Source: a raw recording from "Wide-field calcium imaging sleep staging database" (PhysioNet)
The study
The collection holds widefield GCaMP recordings of the dorsal cortex of 12 mice, taken at 16.81 Hz and scored by the authors in 10 s epochs as wake, NREM sleep, REM sleep or artefact. It was made for sleep staging from calcium imaging.

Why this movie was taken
It is one recording of many, from mouse Ms11, not chosen for what it shows, and may be uneventful. The minute was picked to hold a change of state if there was one; the authors scored all six 10 s epochs as awake. No stimulus is stated. The single panel shows the whole dorsal cortex, front apparently up; single cells are not resolved. Grey level reports processed GCaMP signal: mid-grey is baseline, white +1.8%, black -1.8%; outside the brain is also black. One contrast is used throughout. The whole-brain mean appears to have been removed, so shared slow waves are hidden and regions can look opposed. There are 504 frames over 0 to 60 s (about 0.12 s apart), each the mean of 2 and enlarged 4-fold. Scale not recorded. Small fixed spots are not explained by the record.

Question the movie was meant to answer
How does calcium signal vary across the dorsal cortex over this minute, where and when, and does its pattern change between epochs?

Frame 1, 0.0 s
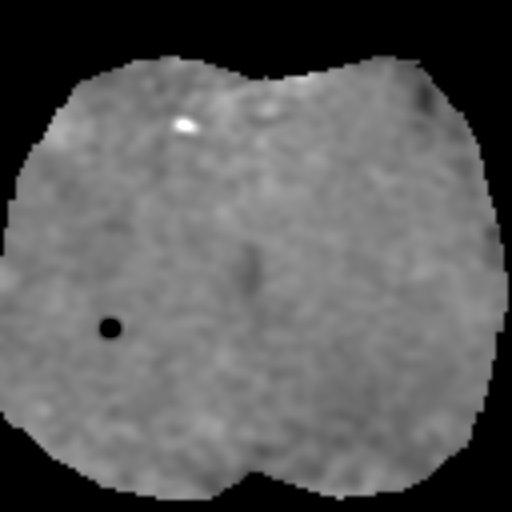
The dorsal cortex of mouse Ms11 is filmed as one sheet spanning both hemispheres, with frontal and motor areas toward the nose, somatosensory areas further back and to the sides, and retrosplenial and visual areas at the rear beside the midline. When neurons fire, calcium enters through voltage-gated channels and GCaMP brightens, so each point pools the activity of many cell bodies and their neuropil; this lab's mice commonly express it in excitatory neurons, though the record does not say so here. Callosal axons link matching areas across the midline, and thalamic and neuromodulatory inputs set the overall state. In other work, wakefulness gives shifting, regionally distinct activity, whereas NREM brings large slow waves. This minute, scored entirely awake, tests how spontaneous patterns move without a stated stimulus.

At this moment no large region stands out: most cortex lies near baseline, with faint, patchy variation and no clear mirrored pair of active areas. The frontal midline is perhaps slightly raised and one posterior territory slightly low. With the brain-wide mean apparently removed, this shows regional balance, not silence. The sharp bright and dark spots lack a matching partner and are probably not neural; the dark midline streak may reflect the large venous sinus.

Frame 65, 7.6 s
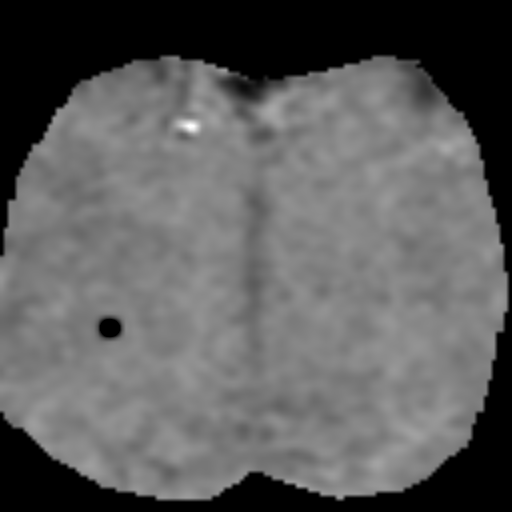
Neurons at the front-lateral margin of one hemisphere, the one without the dark spot, probably fired in a single sustained, local bout. GCaMP there climbed smoothly from about 0.6 s, passed the display ceiling (+1.8%) by 2.5 s, stayed above half its peak from about 1.3 to 3.5 s and reached baseline or below by 5.1 s. Lasting seconds, this fits sustained firing better than a single calcium transient. The opposite margin brightened only faintly, so any callosal or shared drive was very unequal. In other work, tongue-jaw motor cortex is active with licks and small jaw movements (PMC6859494), so an orofacial movement is a guess; behaviour was not shown. Uneven blood correction at the window edge could also contribute.

A different event followed at 4.2 s: the rear margin darkened for about 0.1 s, then small mirrored foci at both front-lateral margins rose by 0.6 to 1% within 0.4 s and were gone by 4.9 s. A brief movement, followed by bilateral orofacial firing, would fit this.

The midline streak lengthened and darkened during the first bout, weakened, then returned by 7.6 s, which strengthens the venous sinus reading and points to changing blood volume. The rest of cortex stayed near baseline, with no large travelling wave, although shared waves would be hidden.

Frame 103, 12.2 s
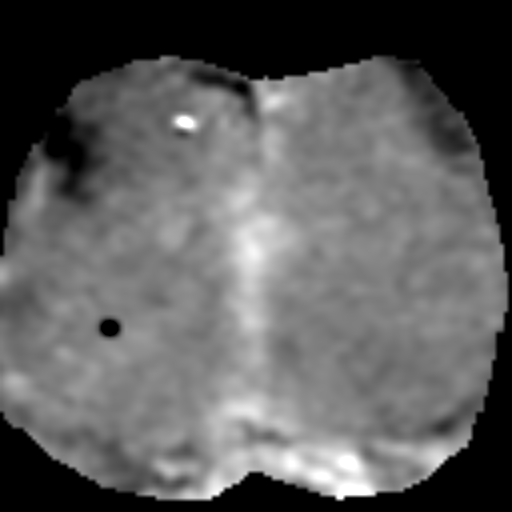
Neurons at the front-lateral margins of both hemispheres probably fired together in two brief bouts, the first just after a small movement. The rear margin opposite the dark spot flickered dark, bright and dark between 8.0 and 8.2 s; compact mirrored foci then reached about 1.4% on both sides, halved within about 0.3 s and were gone by 8.9 s. A second pair peaked at 9.8 s, slightly stronger on the dark-spot side. Mirrored timing and a decay of a few tenths of a second fit shared drive to fast-reporting neurons, though motion at both edges remains possible. These paired foci are briefer and smaller than the sustained one-sided bout at 2.5 s, so they may be a different kind of event.

A larger movement probably began at 11.0 s. At 11.1 s the midline jumped from below baseline to strongly raised, with a short side branch toward the hemisphere without the dark spot and a thin line across the other, resembling the sagittal sinus and joining veins. The rear margin was raggedly dark then and bright a tenth of a second later, and it kept reversing as the midline fell and, by 12.2 s, rose again. Both front-lateral margins were then low, the dark-spot side with a sharp bright rim beside saturated dark, as edge displacement would give. Medial firing may add to the broad band, and mean removal can exaggerate the opposition.

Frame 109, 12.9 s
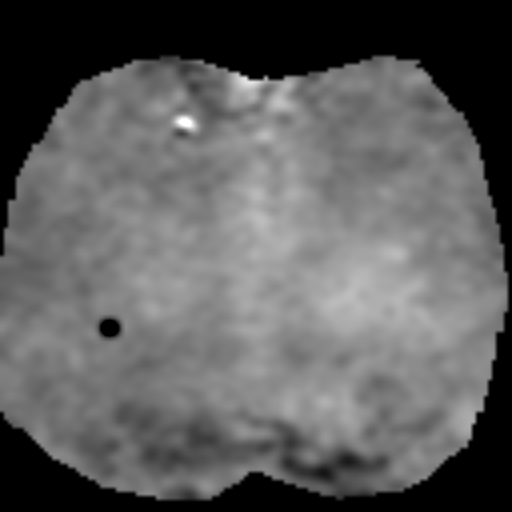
The reversed pattern breaks up, and a broader rise probably reflects neurons firing together in mid-lateral cortex, roughly the somatosensory and parietal territory. In the hemisphere without the dark spot, GCaMP there is hint-like at 12.6 s, clear by 12.8 s and still raised at 12.9 s, about 0.6% against 0.2% in the surrounding cortex, with a much fainter partner across the midline. Its smooth spread and rough mirroring fit callosal coupling or shared thalamic drive better than an edge artefact, and removing a brain-wide mean would shift centre and surround alike, so it could not create this focus. Sensory feedback from the movement is one guess.

Meanwhile the front-lateral margins recover to near baseline by 12.9 s. The midline band halves at 12.3 s, returns at 12.4 s, then fades into a weak, diffuse rise. The fastest GCaMP6f mice halve their signal in about 0.14 s (PMC4177405), so this dip alone does not exclude medial firing. The rear margin, switching from bright to dark between adjacent moments, and the vessel-like branches at 11.1 s still favour brain movement or blood change.

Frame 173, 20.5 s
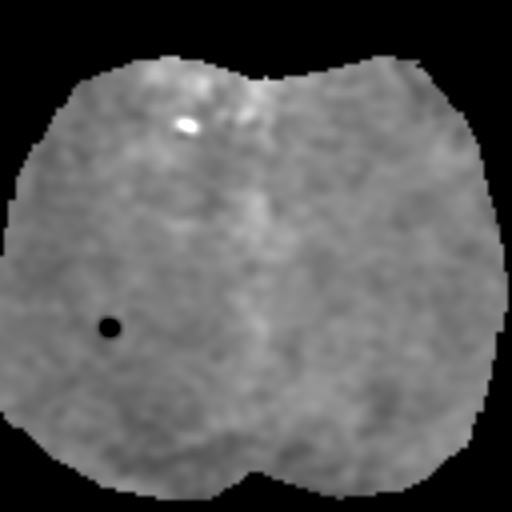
Neurons at the front-lateral margin of the hemisphere without the dark spot probably fired in one sustained bout. GCaMP there climbed from about 13 s, stayed high without a break from 13.6 to 16.3 s, above the display ceiling in part, and was near baseline by about 17 s. The opposite margin rose weakly at 14.2 s, was low at 15.4 s, then had its own slow rise from about 16.9 to 18.8 s, so any shared drive for these slow bouts is loose. Orofacial movement is still a guess.

Two brief movements probably interrupted this. The rear margin darkened for about 0.1 s at 16.3 s and again at 18.3 and 18.6 s. After the first, one front-lateral focus flickered; with the second, compact foci rose on both sides within 0.2 s and were gone by 19.2 s, like the pair at 8.3 s.

The mid-lateral rise faded over 13.5 to 15.5 s with a faint mirrored partner. It began before this margin bout, so it need not be feedback from it.

From about 16.3 s the midline became softly raised and held near 0.5% through 20.5 s. So slow a plateau is unlike the jolts near 11 to 12 s; gradual sinus blood change or steady medial and retrosplenial firing could both give it. No change of state is evident.

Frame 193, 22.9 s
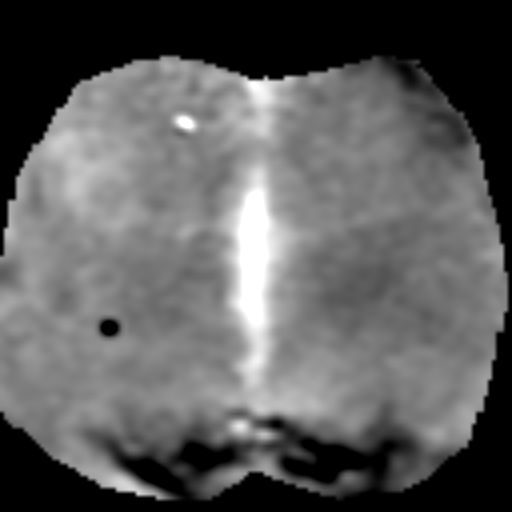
The mouse probably moved abruptly, shifting the brain and altering blood in its large venous sinuses. The rear margin darkened quickly from about 22.0 s, was ragged and saturated by 22.5 s and kept almost the same shape at 22.9 s, with sharp bright-dark pairs at the rear midline. So crisp a pattern fits displaced vessels better than visual neurons falling silent. The midline, softly raised for the previous six seconds, climbed from 22.1 s and neared or passed the ceiling from 22.6 to 22.9 s. The side branch seen at 11.1 s returned at 22.6 to 22.7 s, which strengthens the reading of a vein joining the sagittal sinus; soft flanks leave room for medial motor or retrosplenial firing.

Before this, both front-lateral margins rose moderately at 21.7 to 22.1 s, about 0.8 to 1% in compact mirrored foci, perhaps the start of the movement sequence. By 22.9 s the margin opposite the dark spot was low, while a soft rise inside the other may be somatosensory firing. Mean removal may exaggerate these contrasts. An awake movement explains this without a state change.

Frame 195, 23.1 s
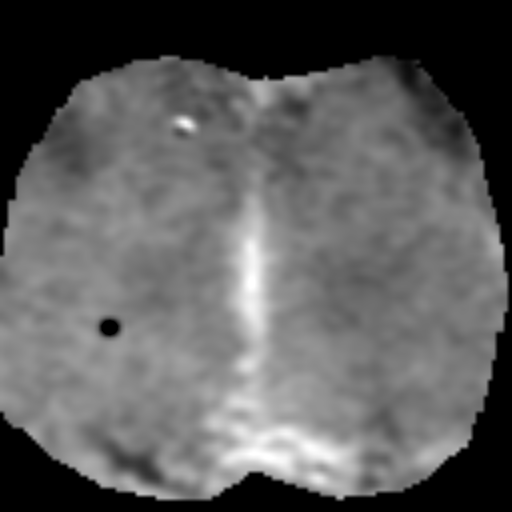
The brain probably slid back or rebounded as the movement ended or reversed, so this change looks mostly mechanical and vascular. The rear margin began losing its dark patches at 23.0 s in the hemisphere without the dark spot, then by 23.1 s turned into bright, curved stripes around the midline, with only a dark wedge left on the other side. Crisp stripes that reverse sign in about 0.1 s fit vessel edges or sinus blood shifting under the window, as at 12.9 s, rather than visual neurons starting to fire.

The midline stayed saturated at 23.0 s, then narrowed and dimmed, while the frontal midline went from bright to mottled and low. GCaMP usually decays more slowly, so the sinus reading gains support.

The soft lateral rise I tentatively called somatosensory also vanished between 23.0 and 23.1 s, with a low patch at its front edge, so I now doubt it was neuronal. Both front-lateral margins are now low. Most remaining cortex stays near baseline, giving no sign of a state change.

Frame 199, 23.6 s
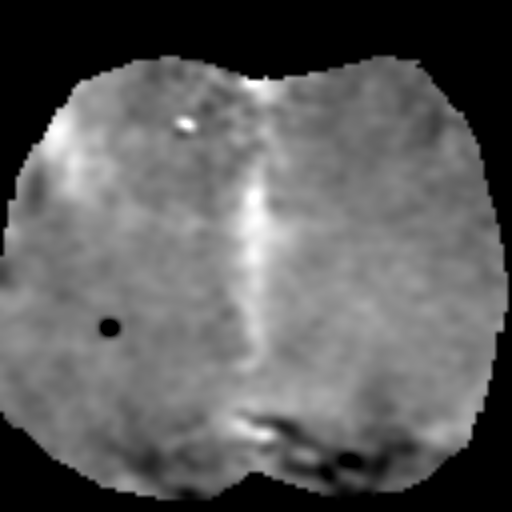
The brain probably swung a second time, so the movement had not ended at 23.1 s as I suggested. The rear margin stayed bright through 23.4 s, with a dark edge just in front, then turned saturated dark by 23.5 s, mainly in the hemisphere without the dark spot, and began breaking up by 23.6 s. The midline faded almost to baseline by 23.4 s and was strong again by 23.6 s. Dark, bright and dark again within about a second fits rocking vessels and sinus blood, perhaps from a repeated movement, better than visual or medial neurons switching.

Mid-lateral neurons may add a real signal: a soft, roughly mirrored rise at 23.4 s, stronger opposite the dark spot and lingering faintly there, resembles the 12.8 s event, though mean removal could create it. The front-lateral margin on the dark-spot side brightened from 23.4 to 23.6 s, but its adjoining dark patch makes orofacial firing hard to separate from motion. Nothing suggests a state change.

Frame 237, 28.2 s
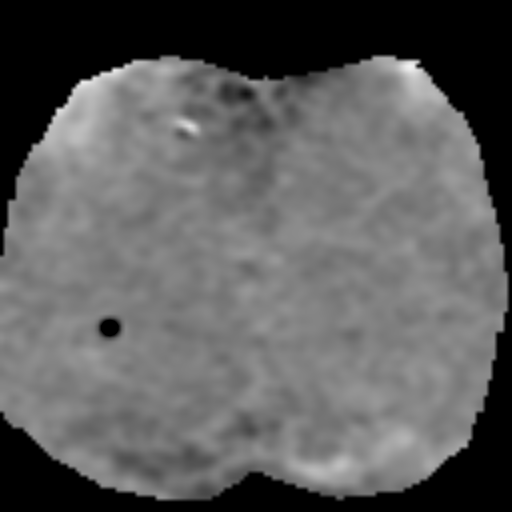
Neurons in mid-lateral cortex, roughly somatosensory or parietal, probably kept firing together as the large movement subsided. In the hemisphere without the dark spot, the rise seen at 23.4 s dipped, then built again through 24.3 s to about 0.4% at 25 to 26.6 s, compact at first and then broader, and collapsed by 27.4 s, with a faint partner across the midline. It recurs where the 12.8 s event was, while the rear margin is fairly calm. Its surroundings rose only about 0.1%, and mean removal, which shifts centre and surround alike, cannot create such a focus, so I give it more neuronal credit than I did at 23.1 s. Sensory feedback after movement or shared thalamic drive are guesses.

The midline settled by 24.3 s to a soft plateau near 0.4%, slightly higher at 26.6 s. Plateau and mid-lateral rise ended together at about 27.2 s, just as the rear margin brightened crisply on one side and darkened on the other, suggesting a smaller movement that waned by 28.2 s. A shared change in drive or in blood at that moment could end both. The dark-spot-side front-lateral margin had begun a slow rise by 27.4 s, and the frontal midline was mottled and low. Nothing indicates a state change.

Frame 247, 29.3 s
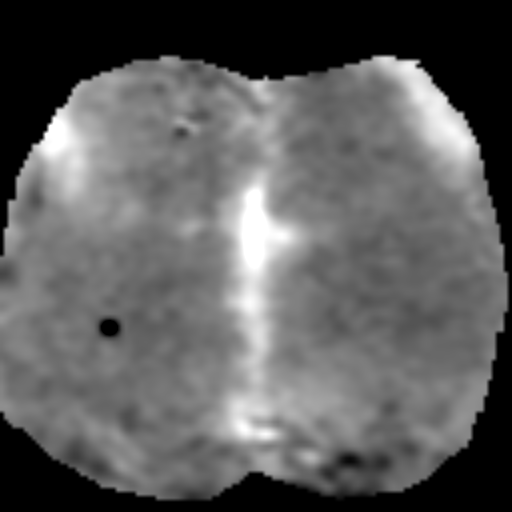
Neurons at both front-lateral margins probably fired in slow, overlapping bouts, and the mouse then probably moved. GCaMP on the dark-spot side had been rising since about 27 s and led the other side by nearly a second; the other side passed the ceiling by 29.1 s. A rear-margin darkening at 29.2 s coincided with sharper foci on both sides, so by 29.3 s the dark-spot side was saturated in part while the other had dimmed to just below the ceiling. Loose shared drive or callosal recruitment fits this staggered build-up; an orofacial movement remains a guess, and chewing or licking can itself shift the brain in other work (PMC12119086). A dark edge beside the dark-spot-side patch keeps motion possible.

The midline was only faintly raised until 29.1 s, then neared saturation within about 0.2 s. GCaMP can rise that fast, but the narrow line with the same side branch as at 11.1 and 22.6 s resembles the sagittal sinus receiving a vein, and crisp rear-midline stripes with ragged dark patches again suggest displacement.

Margins and midline are high together here, so the opposition at 12.2 s is not fixed. The slightly lower cortex between them may reflect mean removal; nothing indicates a state change.

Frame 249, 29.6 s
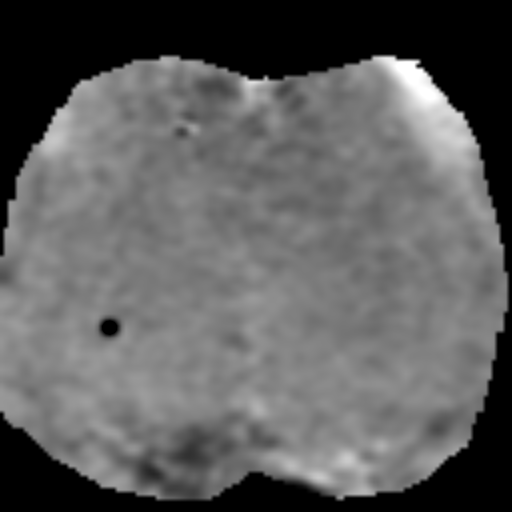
The midline rise collapsed too fast to be mostly neuronal, so displaced brain or changing blood in the sagittal sinus probably produced it. The saturated line and its side branch at 29.3 s were only a faint streak by 29.5 s and gone by 29.6 s, whereas GCaMP usually takes longer to decay; I now give medial motor firing little credit for the branch. At 29.5 s the rear midline brightened into two diverging arms, resembling the sagittal sinus splitting into the transverse sinuses. By 29.6 s the dark-spot side had turned dark there, while the other kept a bright rim, as if the brain were rebounding.

The front-lateral margins separated. The dark-spot side fell from saturated to weakly raised, so motion probably contributed to its peak. Neurons opposite may still be firing: that margin dimmed slightly at 29.5 s, then saturated again toward its front, although edge motion remains possible. Most remaining cortex evened out toward baseline, without signs of a state change.

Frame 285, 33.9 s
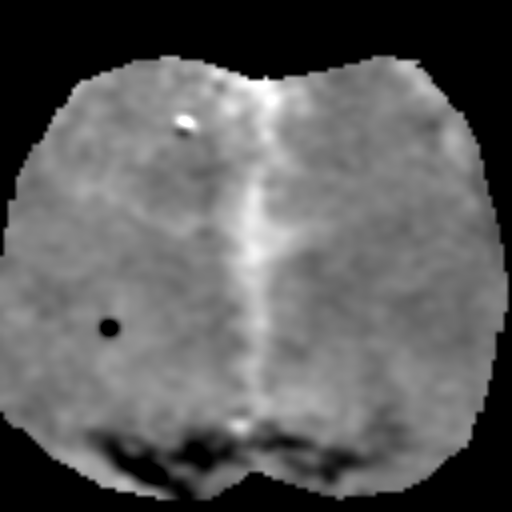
Neurons at the front-lateral margin opposite the dark spot probably wound down first, and the mouse then probably moved twice more. GCaMP there faded smoothly, from saturated at 29.6 s through moderate at 31.0 s to faint by 31.7 s. A decline over one to two seconds suits waning firing better than a mechanical jolt. The rear margin gave one last dark swing at 29.8 s, and the cortex was then nearly even by 31.7 s.

The midline rose slowly, from a faint rear patch at 31.7 s to a soft band by 32.4 s; medial or retrosplenial firing or gradual blood change could contribute.

A brief movement probably came at 32.5 s, when the rear margin darkened. Compact foci at both front-lateral margins then rose by about 1.5% within 0.2 s; the side opposite the dark spot was back to baseline by 33.2 s and the other lasted until about 33.6 s. The rear-first order recalls 4.2, 8.0 and 18.6 s and suits firing that accompanies or follows a movement, perhaps of the mouth or face, though edge motion is not excluded.

From 33.7 s the rear margin turned raggedly saturated on both sides, and by 33.9 s the midline was strong, with the side branch of 29.3 s and a thin curved line across the other hemisphere, probably veins joining the sagittal sinus. This again suggests movement, not a state change.

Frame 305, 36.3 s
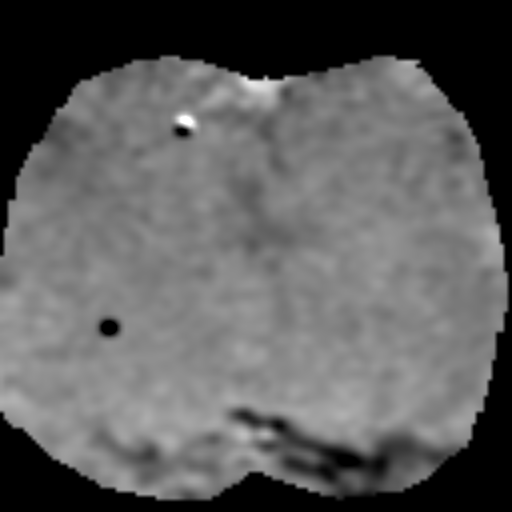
The brain probably rocked several times over about two seconds, or its venous blood surged repeatedly, rather than staying displaced. The rear margin was raggedly dark at 33.9 s, bright at 34.4 s, dark again by 34.5 s, and dark on one side but bright on the other near 35.4 s; it was darkest on both sides at 35.8 s and by 36.3 s kept saturated patches only opposite the dark spot.

The midline swung with it, high at 33.9, 34.9, 35.4 and 35.6 s, near baseline at 34.4 s and gone by 36.3 s. Changes of about 1% within a tenth of a second, in a narrow line, suit the sagittal sinus better than medial neurons. The side branch bright at 33.9 s now appears faintly dark in about the same place. A vessel footprint reversing sign favours blood or motion, although lower medial firing is not excluded.

Neurons at the front-lateral margin opposite the dark spot may have fired again: GCaMP rose there from 33.9 s, was clearest at 34.5 to 35.0 s and faded by 35.6 s, slowly enough to differ from the rocking. The other side matched it poorly, with a dark patch near 35.3 s. The remaining cortex evened out, without signs of a state change.

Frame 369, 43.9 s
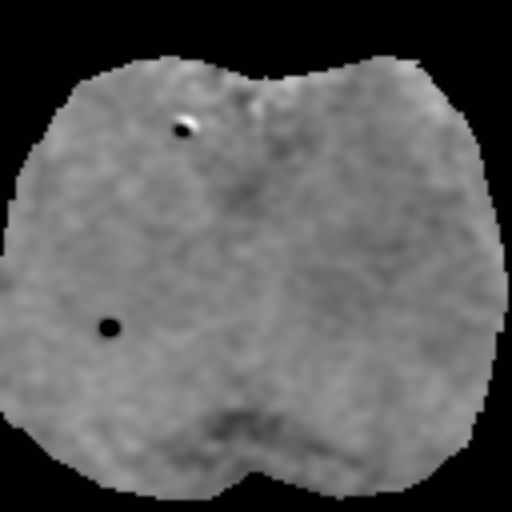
Neurons at both front-lateral margins probably fired in three overlapping bouts, so the seconds after the rear vessels settled at 37.6 s were not quiet. GCaMP at the dark-spot-side margin rose slowly by about 0.8% from 36.9 to 38.9 s. At 39.3 s the rear margin changed abruptly and compact mirrored foci jumped by 1.5% or more on both sides, fading by 40.0 s. The margin opposite the dark spot then climbed smoothly from about 40.1 s, passed the display ceiling by 41.4 s and stayed high until 42.9 s. A further rear jolt, dark for one moment at 42.1 s, came just before the other side joined at 42.4 s; by 43.9 s both were nearly at baseline.

The slow one-sided climb grew on a steady rear margin, so I credit it mainly to neurons. The paired foci follow rear jolts by 0.1 to 0.3 s, as at 32.7 s, which suits firing tied to a brief movement, perhaps orofacial, although edge motion remains possible.

The front midline fell as the margins rose, was lowest near 42.4 s and largely recovered by 43.9 s, so the opposition seen at 12.2 s recurs in mirror form. Sinus blood or lower medial firing could cause it; mean removal may deepen it. A faint mid-lateral dip opposite the dark spot and a dark arc at the probable sinus junction accompany it. Nothing suggests a state change.

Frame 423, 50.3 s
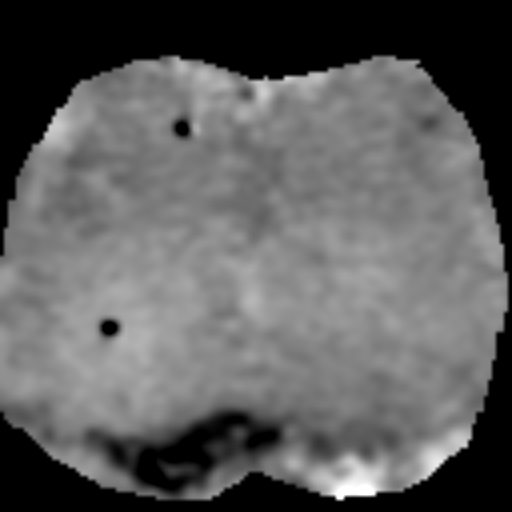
Neurons at both front-lateral margins probably fired again soon after the last bout, so the cortex was not quiet before the next large movement. The rear margin darkened for one moment at 43.9 to 44.0 s, and compact mirrored foci followed at once, nearing the ceiling (about 1.7% and 1.4%) at 44.2 to 44.4 s and gone by 45.1 s. A weaker pair peaked at 47.3 s, on top of a slow rise on the dark-spot side from 46.8 to 47.9 s, this time without an obvious rear jolt. The front midline was low during these bouts, consistent with changing sinus blood or weaker medial firing, and the dark arc at the probable sinus junction weakened.

The mouse then probably moved from 49.6 s. The rear margin turned raggedly dark, was bright from 49.7 to 50.1 s, and by 50.3 s was saturated dark on the dark-spot side and bright opposite. So many reversals within a second favour displaced vessels over visual neurons switching. The midline was only weakly raised throughout, so brain displacement need not bring a midline surge. The dark-spot-side front margin brightened near 50.0 s, perhaps firing, perhaps motion.

The broad, faint posterior rise across both hemispheres at 50.3 s appeared within a tenth of a second, which suits a mean-removal offset from the very dark rear margin better than firing. Nothing indicates a state change.

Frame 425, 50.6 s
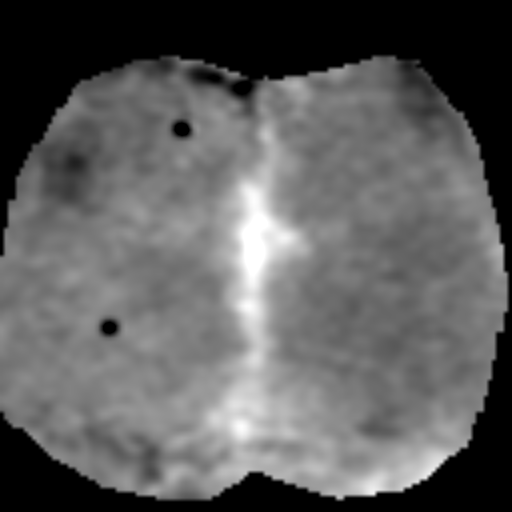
The brain probably kept moving, about a second after the first rear reversal, and blood in its venous sinuses changed. The rear margin's dark patches thinned and spread across the midline by 50.5 s, then largely cleared by 50.6 s, as the probable sinus junction brightened.

The midline rose from near baseline to moderate at 50.5 s and saturated by 50.6 s, with a side branch toward the hemisphere opposite the dark spot, as at 11.1, 22.6, 29.3 and 33.9 s. This recurring shape favours the sagittal sinus and a joining vein, although GCaMP can rise this fast and medial neurons may contribute.

The front-lateral margins fell as the midline rose, and the bright patch on the dark-spot side was gone by 50.5 s, so motion probably explains it better than firing. The broad posterior rise also faded within 0.3 s, which supports a mean-removal offset over somatosensory firing. Nothing suggests a state change.

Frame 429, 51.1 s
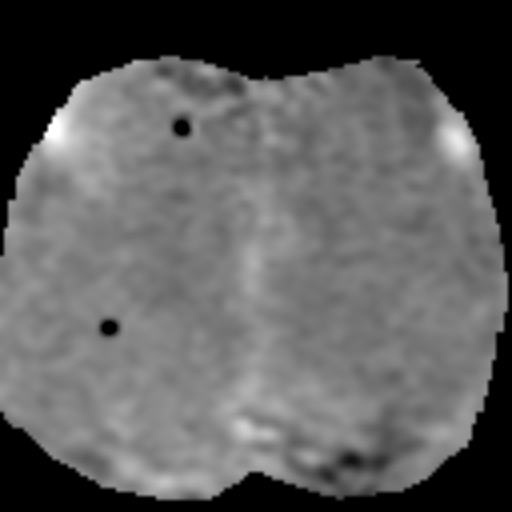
Neurons at both front-lateral margins probably began firing as the abrupt phase of the movement eased. GCaMP rose first opposite the dark spot, faintly at 50.8 s and clearly by 50.9 s. The dark-spot side lost its dark patch by 50.8 s, then brightened above the ceiling by 51.1 s, with a soft flare inward. These compact, roughly mirrored foci resemble those that followed rear jolts at 32.7, 39.4 and 44.2 s. They built while the rear pattern barely changed, which favours a neuronal share, though a lasting shift at the edges could contribute. Because they again follow the movement, sensory feedback is as plausible as an orofacial command.

The midline fell from saturated to faint between 50.6 and 50.7 s, partly rebounded at 50.8 s and faded again. GCaMP usually cannot decay that fast, so sinus blood or brain motion remains the better reading. A ragged dark patch that appeared opposite the dark spot at the rear by 50.8 s persists, so the vessels have not settled. Nothing suggests a state change.

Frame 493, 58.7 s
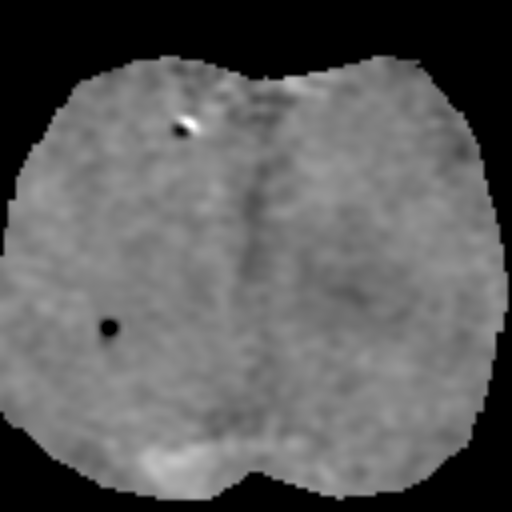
Neurons at the front-lateral margin opposite the dark spot probably fired in a fresh, slow bout after the movement settled. The earlier bilateral foci peaked at about 51.3 s and had largely faded by 52.4 s. At 52.9 s the rear margin jolted once more, as thin dark curved lines around the midline, and a weaker pair of foci (about 0.7%) followed at 53.3 to 53.6 s; all was quiet by 54.9 s. GCaMP then climbed on one side only, above half height from 55.1 to 57.3 s with a peak near 56.3 s, and faded by 58.1 s. No rear jolt accompanied this rise, and the front spot, newly a bright-dark pair since 51.4 s, kept its form, so the brain was probably steady. This favours firing over edge motion, though not callosal symmetry. Like the climbs at 2.5, 15 and 41.4 s, it is broad, reaches far forward and lasts seconds, unlike the compact paired foci.

The front midline was already low at 54.9 s, deepened with the bout and partly recovered, repeating the 42.6 s opposition; sinus blood, weaker medial firing or mean removal could contribute. A soft rear rise on the dark-spot side, present since the movement, persisted to 58.7 s, perhaps visual firing or slow blood change. A faint mid-lateral dip opposite the dark spot remains uncertain. Nothing indicates a state change.

